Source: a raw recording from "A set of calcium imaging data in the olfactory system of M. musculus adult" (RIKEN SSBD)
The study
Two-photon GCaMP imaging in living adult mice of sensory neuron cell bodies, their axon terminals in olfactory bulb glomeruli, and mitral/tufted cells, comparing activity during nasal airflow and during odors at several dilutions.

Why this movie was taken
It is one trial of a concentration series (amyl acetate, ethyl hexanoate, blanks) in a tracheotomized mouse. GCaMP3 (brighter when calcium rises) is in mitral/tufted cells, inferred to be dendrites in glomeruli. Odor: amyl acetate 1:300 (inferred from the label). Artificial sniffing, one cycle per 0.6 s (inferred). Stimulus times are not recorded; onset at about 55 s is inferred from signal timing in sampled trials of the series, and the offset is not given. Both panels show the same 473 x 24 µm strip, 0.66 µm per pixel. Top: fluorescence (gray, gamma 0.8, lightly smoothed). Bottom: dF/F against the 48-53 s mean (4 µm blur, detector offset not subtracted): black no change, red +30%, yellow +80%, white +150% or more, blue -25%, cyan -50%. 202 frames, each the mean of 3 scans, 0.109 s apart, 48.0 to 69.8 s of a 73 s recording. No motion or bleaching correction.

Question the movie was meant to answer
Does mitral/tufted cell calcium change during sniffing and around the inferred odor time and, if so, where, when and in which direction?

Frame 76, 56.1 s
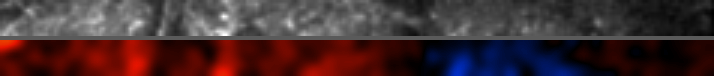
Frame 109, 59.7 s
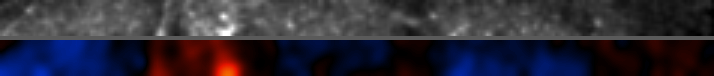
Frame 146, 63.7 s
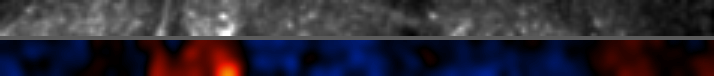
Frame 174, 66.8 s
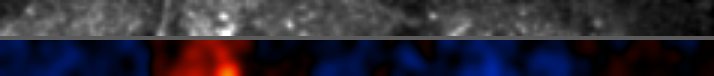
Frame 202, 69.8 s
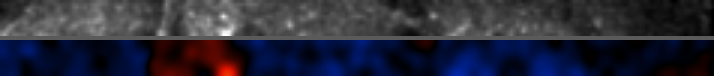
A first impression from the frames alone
Core calcium ramps for about 8 s while the surrounding part of the group plateaus and then drains between volleys. In the kymograph the outer part jumps near 55.2 s and fluctuates around a plateau. The core climbs to peaks near 61.8 and 63.1 s, and after 63.3 s it stays raised when the outer part falls to near baseline in troughs. GCaMP3 summation alone should approach a steady level within a second or two given its known decay, so an 8 s ramp suggests growing drive, recurrent excitation within the tuft, slow dendritic calcium accumulation, or a distinct cell or adjoining glomerulus (inference). The core lies at the strip edge, so drift of a bright structure into view is a competing cause.

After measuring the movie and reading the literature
A small hot spot outlasts its smelling unit
In one recording from one mouse smelling amyl acetate, a roughly 10-micrometre spot at the edge of the view kept brightening for about 5 seconds and stayed bright after the tissue around it had faded, but this ramp appeared in only one of four odor recordings and its cause is untested.

The tests that would settle this cannot be run here: there is no calcium-independent channel, no taller field, no sensory-axon recording of the spot and no repeat of this trial. The ramp is present in 1 of 4 odor trials, absent in the blank, and comes from one mouse.

Mitral and tufted dendrites in one glomerulus share input, so calcium might be expected to move together across the tuft. In this amyl acetate 1:300 trial it does not. A spot about 10 um wide, cut by the lower edge of the strip, goes from 25 to 47% between 55.3-57 and 61-63.3 s, while the tissue above it slips from 17 to 12% and the left part of the group stays near 12-19%. Its slope is the steepest of 116 tiles. The climb is mainly 56-60 s, so about 5 s rather than 8. After 63.4 s the surround falls close to baseline between sniff volleys while core troughs stay at 12-29%.

Lateral motion does not explain it: drift below half a micrometre predicts a fall of about 1%. Blur, averaging and color scaling do not create a 5 s difference, and the core is not clipped. Focus change remains possible. The ramp is weak in the inner rows, and a second lower-edge spot 44 um away rises with the core in both amyl acetate trials. Against a pure focus cause, texture stays stable, and another edge spot and the ethyl hexanoate trials do not follow that pattern.

Among the other movies, the core outlasts its surround in Aa8100 but declines instead of ramping. In Ehx100 it is a scaled copy (R2 0.993), both reach half at 61.7 s, and a 120% load clears without lag, so GCaMP3 kinetics or a fixed slow store is not enough. Ehx300 is less clean: both reach half together, but the core/left ratio moves from 1.06 to 1.49.

The best explanation is that one or few mitral/tufted or external tufted cells here are driven or sustained differently in the amyl acetate trials (inference, about 55%); an adjoining structure (about 20%) and focus (about 15%) are the main rivals. Input, recurrence and plateau spiking are all untested.

The nearest opened paper reports late and varied mitral cell time courses in 15 s odors; others report slowly facilitating glomerular input and sister cells with differing timing. What is left as new is a slow spot within one presumed tuft, and the probable source paper was not readable.

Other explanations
1. Lateral drift, <5%. Measured shift <=0.32 px in y and 0.62 px in x (0.2 and 0.4 um) predicts -0.1 to -1.5% at the core; imposed 1 px shifts are recovered as 0.96-0.99; even 6 px gives +5.7%. A structure wholly below the strip cannot be simulated; the measured motion is outward.
2. Focus (z) drift at the lower edge, ~15%. Cannot be tested without a calcium-independent label. For: the x-160 edge spot rises with the core in both amyl acetate trials (r=0.83, 0.81), and static spot x 600 correlates weakly in Aa300 (r=0.58). Against: off-group texture contrast stays 0.33-0.37, edge spot x 460 follows a different course (-19, -21, -17, +1%), and in Ehx100 the x-160 spot stays +17% while the core is at -16%.
3. Adjoining glomerulus or a process clipped by the edge, ~20%. For: maximum at the bottom rows, 24 um field. Against: core follows the group in the blank and Ehx100.
4. Indicator summation or fixed slow dendritic accumulation alone, ~5%. Against: Ehx100 has no lag; parameters do not transfer.
5. Display processing. 4 um blur mixes core and surround and so reduces their difference; averaging 3 scans (0.1 s) cannot create a 5 s rise; unsubtracted offset rescales amplitude, not time course. The excerpt ends at 69.8 s, so full recovery is unseen.

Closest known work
Nearest: PMC4219419 (passages opened). Same: during 15 s odor, mitral cells of one bulb show rich, late time courses while tufted cells are alike; it cites same-glomerulus mitral cells with distinct profiles. Differs: somata, not a spot within one tuft. Left as new: a slow spot inside one presumed tuft, seen ramping in 1 trial.
PMC8059884 (passages opened). Same: successive inhalations give facilitating or adapting glutamate input and matching mitral/tufted calcium, depending on odor and concentration. Differs: whole glomeruli, 2-4 s odor.
PMC6597857 (passages opened). Same: sister tufted cells of one glomerulus differ in time course. Differs: single-inhalation timing.
PMC8578712 (passages opened). Blocking postsynaptic glutamate receptors leaves facilitating and tonic glutamate dynamics. Whole glomeruli.
PMC6265328 (passages opened). Microdomains within glomeruli; sensory-axon signal, tuning rather than kinetics, rare in OMP+/- mice.
PMC5890244 (passages opened). Sister mitral/tufted cells with diverse timing; first sniff only, electrodes.
PMC3578271, PMC3610170, PMC4585128, passages opened: no within-glomerulus ramp in passages read.

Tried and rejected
- Lateral drift as cause: rejected by registration with a positive control and simulated shifts.
- A universal slow integrator of the surround: rejected, parameters do not transfer.
- The ramp as general amyl acetate behaviour: rejected, the Aa8100 core declines at -3.8 %/s.
- The ramp lasting 8 s: not supported, flattens near 60 s.
- My earlier wording that the separation is absent in Ehx300: narrowed after the core/left ratio and slope were measured.
- My earlier focus estimate of ~7%: raised to ~15% after the x-160 edge spot was found to co-rise.
- Color-scale saturation of the core: none in any movie.
- The left spot (x 184-200) as a second ramping site: ends higher by only 3.9% in Aa300, though it outlasts its neighbour in Aa8100.
- Repeated frames: none. A check failed on a missing module.

